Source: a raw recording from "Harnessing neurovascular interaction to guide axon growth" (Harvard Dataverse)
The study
The authors grow small vessels from human brain endothelial cells (hCMEC/D3, unlabelled) and GFP-labelled human brain pericytes in a collagen/hyaluronan gel inside a microfluidic device. One part of the work tests the barrier of these vessels. No neurons or axons are described in this assay.

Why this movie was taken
It is one of several stage positions from what is inferred to be a May 2017 pilot of the barrier assay. The collection was made to measure how dye in the gel enters vessel lumens, with or without thrombin in other recordings. Here 4-kDa FITC-dextran is perfused through the gel, outside the vessels (cells and dye inferred from the paper). Culture age, condition, pump rate and perfusion onset are unrecorded. GFP and dextran share one grey channel (488 nm): bright cells are GFP pericytes, diffuse grey is dextran, and dye-excluding cells or lumens look dark. Single confocal plane, 1.24 µm/pixel (field about 635 µm wide), 95 frames 6.4 s apart, 0 to 10.0 min from frame 1. Contrast is fixed, gamma 0.7; the movie is not registered, so gel or focus drift can move cells or take them out of plane. The field need not contain a lumen.

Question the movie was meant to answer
How does fluorescence in the gel, and in any dark regions, change over time during perfusion?

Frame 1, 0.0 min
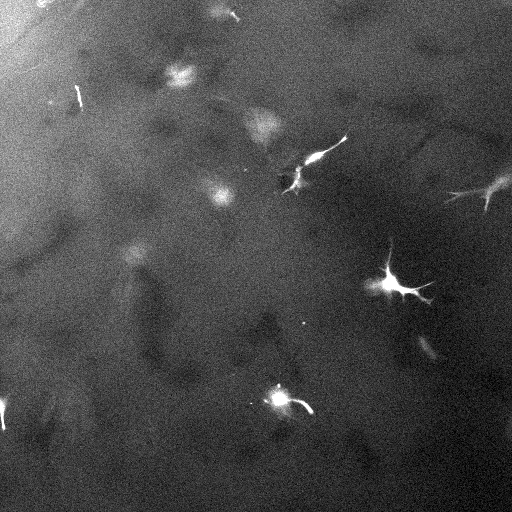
This gel models the outer side of a brain capillary. Unlabelled brain endothelial cells should line lumens and seal their borders with junctions, while GFP pericytes sit on or near them and, in other work, help tighten that seal. The 4-kDa dextran is small enough to move through the hydrated collagen/hyaluronan mesh but should cross an intact endothelium slowly. The assay therefore asks whether dye-poor spaces stay dark as the surrounding gel fills, a test of leakage from gel into lumen, the reverse of the usual blood-to-tissue direction.

Dye probably already occupies part of the gel: diffuse signal is strongest at one corner and fades toward the branched pericytes on the far side, as expected if dextran is arriving from that corner, although gel autofluorescence or uneven illumination could contribute. The pericytes are dispersed, and several are well spread, with branching processes that suggest adhesion to the matrix. One has a compact body with a single thick process, and blurred ones lie outside the plane. Soft dark bands and patches, including an elongated one below a blurred pericyte, may be endothelial cells, cords or lumens that exclude dye, but none has a clear wall, so no vessel can be confirmed yet.

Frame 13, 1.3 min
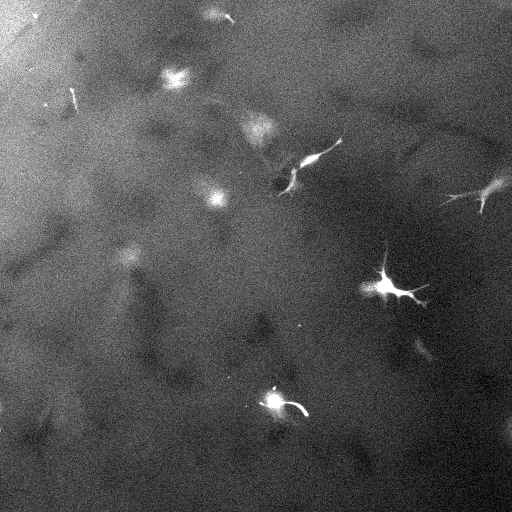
Dextran is probably still spreading through the gel. The diffuse signal in the middle of the field rises by nearly a fifth, and the dimmer gel around the branched pericyte gains about the same proportion, while the corner opposite the dye-rich side stays dimmest of all. A 4-kDa dextran diffusing freely could cover on the order of 100 µm in this time, so diffusion, with or without flow, could account for the gain.

Several dark areas stay dark and are easier to see against the brighter gel. Their darkness grows in step with the gel's signal, as expected for cells or spaces that exclude dye, although shading would scale the same way. The clearest is a rounded profile about 20 µm across, holding a little under half the signal of the gel beside it, with a pericyte process lying along its side. It could be an unlabelled endothelial cell or a small lumen in section; without a visible wall, its darkness cannot yet be read as barrier function.

The pericytes keep their shapes and all shift about 7 µm together with the dark patches. That shared, rapid movement is gel or stage drift, not migration, and a focus change probably explains the fading of fine processes beside the rounded profile.

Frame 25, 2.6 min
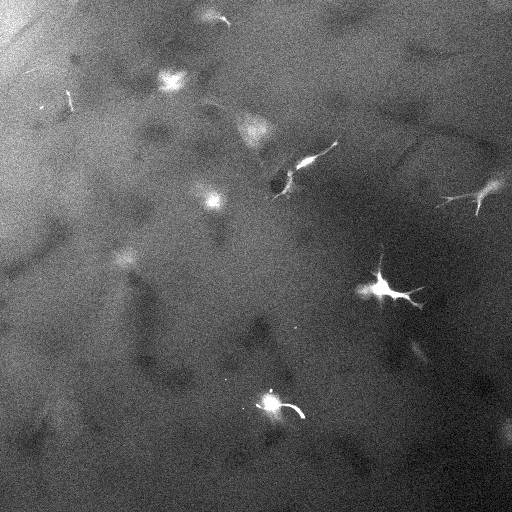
Dextran keeps filling the gel without a sharp front, and the pattern fits arrival from the bright corner. Gel near that corner gains about 8% in this interval, the middle about 17% and the zone around the branched pericyte about 21%, so the dim gel is catching up in proportion. Spread over roughly 100–200 µm in this time would not level a gradient across a field more than 600 µm wide, so distance from the source can explain part of the dimness; an out-of-plane structure shading the zone or uneven illumination could add to it.

Unlabelled structures are easier to see as their surroundings brighten. A thin, dark branched line above the right-hand pericyte, well over 100 µm long and about 10 µm wide, was faintly present from the start. Its length and fork suggest an endothelial cord or narrow vessel, but it shows no resolved wall or lumen. The 20 µm rounded profile stays at just under half the signal of the adjoining gel, so there is no sign of selective dye entry, whether it is a cell or a lumen.

The pericytes keep their shapes and move about 5 µm together with the dark structures, so the gel or stage is still drifting.

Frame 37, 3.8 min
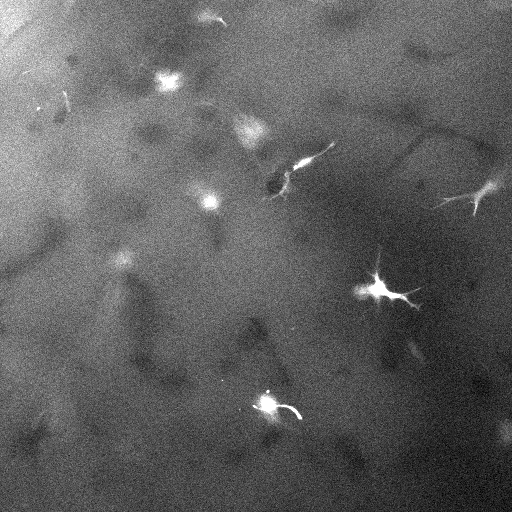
Dextran keeps accumulating across the gel. The matrix around the branched pericyte gains nearly a fifth, without a front, while gel near the bright corner gains only about 5%; the dim side still holds much less dye but is closing the gap in proportion, as expected for a tracer spreading away from a source. Small dark spots are discernible in this dim zone, as expected if dye outlines cells that exclude it, although a slight change of focal plane could also affect them.

Both arms of the forked structure above the right-hand pericyte can be traced, and they brighten only in proportion to the gel around them, which is consistent with an unlabelled endothelial cord or narrow vessel. A second, fainter strand runs from a dark patch toward the compact pericyte. Neither shows a wall or gains dye faster than its surroundings, so a solid cord and a sealed lumen remain indistinguishable.

The rounded profile stays at just under half the signal of the gel beside it, so nothing indicates selective dye entry. Pericytes and dark structures shift together by about 4 µm, so drift continues, with no clear migration or contraction.

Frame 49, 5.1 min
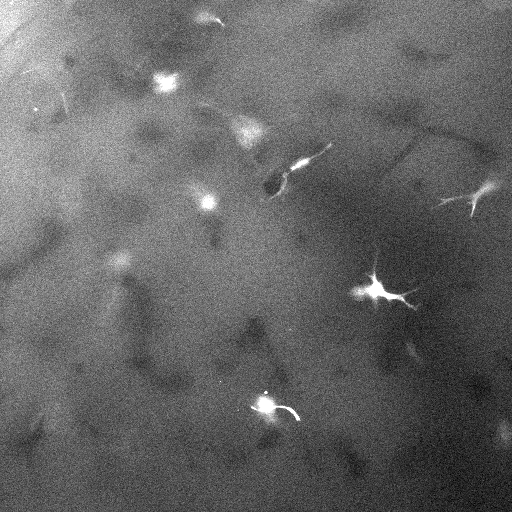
Dextran continues to load the gel: the middle of the field gains about 10% and the zone around the branched pericyte about 15%, while the bright corner slows to about 4%. The source side is therefore nearing its final level sooner than the far side, as diffusion from that corner would produce.

The unlabelled network shows no selective filling. The fork's arms and the strand toward the compact pericyte remain about a fifth to a quarter darker than the adjoining gel, unchanged although both have brightened. The dark band below the blurred pericyte can be followed round a curve as an L-shaped path about 150 µm long. These shapes suit endothelial cords or narrow vessels, but no wall separates cord from lumen.

The rounded profile remains dark. The adjacent pericyte process follows its margin as a smooth arc, suggesting contact with an endothelial cell or small vessel. That process has been dimming and losing its side spikes, so a change of plane probably shaped the arc rather than active wrapping.

Shared drift has slowed to about 3 µm, perhaps as the gel or stage settles; no pericyte clearly migrates or contracts.

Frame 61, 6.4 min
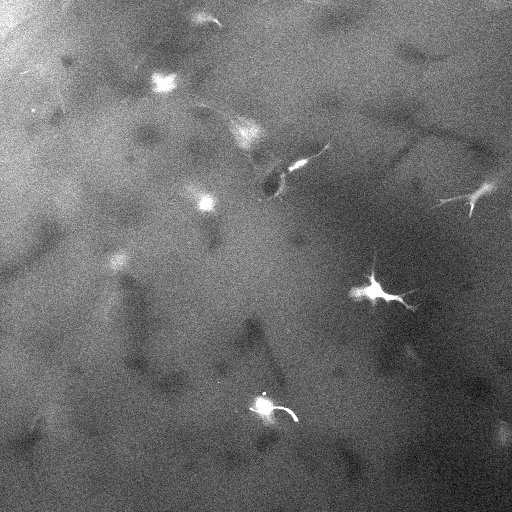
Dextran is still loading the gel at a useful rate. The middle gains about 8%, the zone around the branched pericyte about 12% and the far corner about 17%, while the bright corner gains only 3%. The dimmest gel is thus filling fastest in proportion, which fits dye spreading from the bright side. The dark structures show no selective filling: the fork and the strand toward the compact pericyte keep the same proportion of the adjoining gel's signal. Without a wall or lumen, that darkness does not demonstrate a barrier.

The optical section is probably moving through the cells. The blurred pericyte above the rounded profile continues to sharpen, with one long process and a fainter one directed toward that profile, while the arc along the profile's side fades and a fine filament near the dye-rich corner has faded from view. Gains and losses together fit a focal shift better than growth or retraction. The rounded profile stays dark and now looks like an elongated oval, perhaps an oblique cut through a cell or small vessel that two pericytes approach; actual contact is unresolved.

Shared drift is about 2.5 µm, with no clear pericyte migration or contraction.

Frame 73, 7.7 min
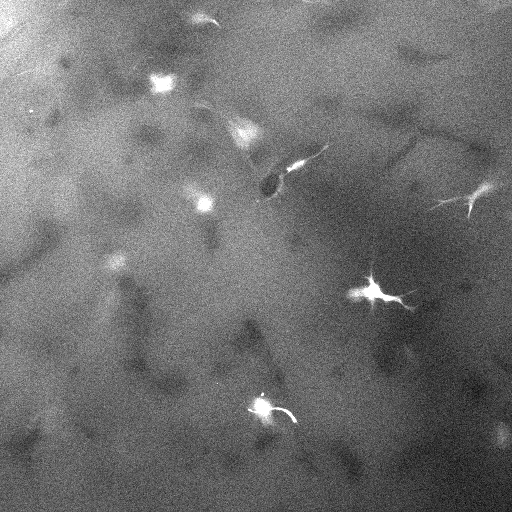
Dextran loading is slowing but has not levelled off. The middle of the field gains about 7%, the zone around the branched pericyte about 10% and the far corner about 15%, against under 3% near the bright corner. Gel close to the source is approaching a steady level, while distant gel is still waiting for dye, so part of the dim zone's lag reflects delayed arrival; local shading may deepen it.

The rounded profile is a smooth-edged oval, roughly 20 by 30 µm and still just under half as bright as the adjoining gel. One pericyte's process borders its side and lower margin, and a fine process from the blurred pericyte points toward its other side. That outline suits an obliquely cut small vessel or a dye-excluding cell with pericytes beside it. Since no endothelial wall is resolved, the absence of selective filling still cannot be credited to junctions.

The branched pericyte's upright process has dimmed while the blurred pericyte sharpens, so the focal plane is probably still shifting; the forked strand keeps its width and contrast. Cells and dark structures move together by about 2 µm, with no clear migration or contraction.

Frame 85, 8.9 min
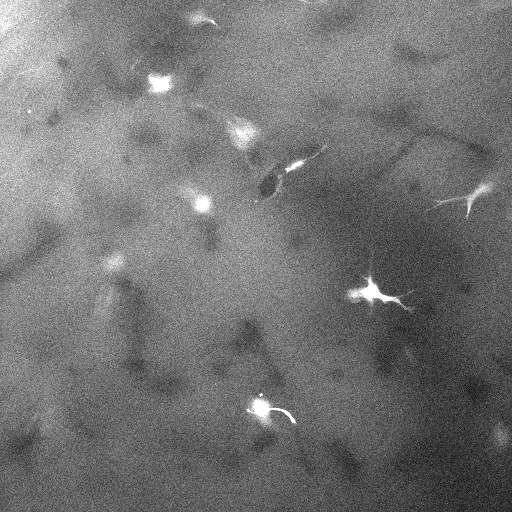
Dextran in the gel is still rising: the middle gains about 6% and the zone around the branched pericyte about 9%, while gel near the bright corner gains only 2–3%. The middle is filling more slowly than at the start, but the branched pericyte's zone still gains about as fast as it did then, as expected far from a source. With dye outside still climbing, the dark structures continue to be tested, and none gains signal faster than the gel around it.

The oval profile stays dark and tapers toward the adjacent pericyte, and a narrow dark strip lies along that cell's long process. A second small dark profile sits below the blurred pericyte, bordered by its fine process, and is better defined than at the start. Together these suggest that both pericytes lie along unlabelled cells, possibly endothelial cords or a small vessel cut obliquely, though the profiles are not visibly joined and no wall is resolved.

The fork and the strand toward the compact pericyte keep their width and contrast, so nothing shows them remodelling, while the process along the oval continues to dim as the plane moves. Shared drift of about 2 µm continues, without clear pericyte migration or contraction.

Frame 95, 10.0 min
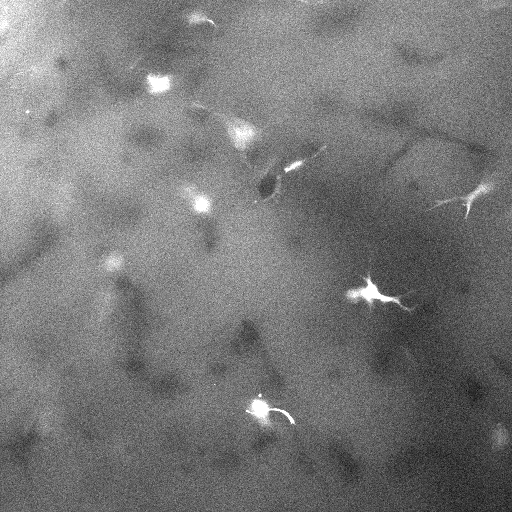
Dextran is still entering the gel when the recording ends. In this last minute the middle gains about 4%, the zone around the branched pericyte about 6% and the far corner about 9%. Over ten minutes the middle has roughly doubled and the branched pericyte's zone has gained more in proportion, though it remains dimmer. Signal inside the oval has roughly doubled too, yet stays just under half that of the adjoining gel, and the forked strand also keeps pace with its surroundings. Out-of-focus dye above and below explains such a proportional rise most simply, but a small entry cannot be excluded. Solid cells would also stay darker, so without a resolved wall or lumen this field cannot test the endothelial barrier.

The blurred pericyte, now sharper, shows a process running away from the oval profile toward a short, fine filament that probably belongs to the same cell, which would span well over 50 µm. A faint process lies along the oval's upper side, while the neighbouring pericyte's curved process is faint and patchy and the branched pericyte's upright process has faded. A moving focal plane explains these mixed changes better than growth or retraction. Shared drift is down to about 1 µm, with no clear pericyte migration or contraction.

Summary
The assay asks whether 4-kDa dextran, loaded into the gel, crosses an endothelial barrier into vessel lumens. Dye was probably already present at 0.0 min, brightest toward one corner. The matrix then brightened without a front through all ten minutes: about 1.5-fold near that corner, 2-fold in the middle and nearly 3-fold around the branched pericyte (approximate, because the detector's black level is unknown). Loading near the bright corner slowed to under a third of its initial rate, whereas the far side kept gaining about as fast as at the start or faster. That ordered delay is what a small tracer spreading from the corner should give, with or without flow. Dye had not reached steady state when recording stopped.

Unlabelled structures were easier to see as their surroundings brightened: a forked strand, a strand toward the compact pericyte, and an oval profile flanked by pericytes. All brightened only in proportion to nearby gel. The pericytes kept their general form; some processes dimmed while other cells sharpened, as expected from a moving focal plane. All cells drifted together by about 26 µm, fastest early, without clear migration or contraction.

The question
Largely answered for the gel. Its fluorescence rises throughout, fastest early in the middle of the field and still by about 4% there in the last minute; comparing 0.0, 5.1 and 10.0 min shows this best. The branched pericyte's zone stays dim but gains proportionally more than the bright side. The oval holds just under half, and the forked strand about three-quarters, of the adjoining gel's signal throughout. Signal in the oval therefore doubles along with the gel, most simply from out-of-focus dye. No selective filling is seen, but slight entry cannot be excluded.

Barrier function is not answered. No endothelial wall or confirmed lumen is resolved, and solid cells would also exclude dye. Drift, focal change and an unknown perfusion onset prevent a permeability estimate, and the field's thrombin condition is unrecorded.

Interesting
1. Two pericytes extend processes toward the dark oval, roughly 20 by 30 µm. They may be contacting a small vessel or a single endothelial cell. That the oval stays darker than the gel is certain; contact and vessel identity are not. A z-stack with CD31 and basement-membrane laminin staining would tell.

2. The forked strand, over 100 µm long and about 10 µm wide, has no GFP pericyte visibly running along it. It could be an endothelial cord or vessel not yet covered by pericytes, a guess because coverage may lie out of plane. CD31 staining with three-dimensional pericyte mapping would test this. Comparing dye entry between covered and bare segments would show whether coverage matters, since other models disagree: pericytes improved the barrier in one (PMC12910996) but left healthy monolayers unchanged in another (PMC6551886).

3. From the start, a dim diagonal band runs from near the oval past the branched pericyte, with brighter gel on both sides. The timing of dye arrival varies smoothly across it, so late arrival alone does not explain the band. Two neighbouring fields have their dim areas elsewhere, which argues against uneven illumination as the main cause. A larger out-of-plane vessel or cell mass could exclude dye or shade it; denser matrix is another possibility. Confidence is low. Z-stacks and a second tracer would separate these.

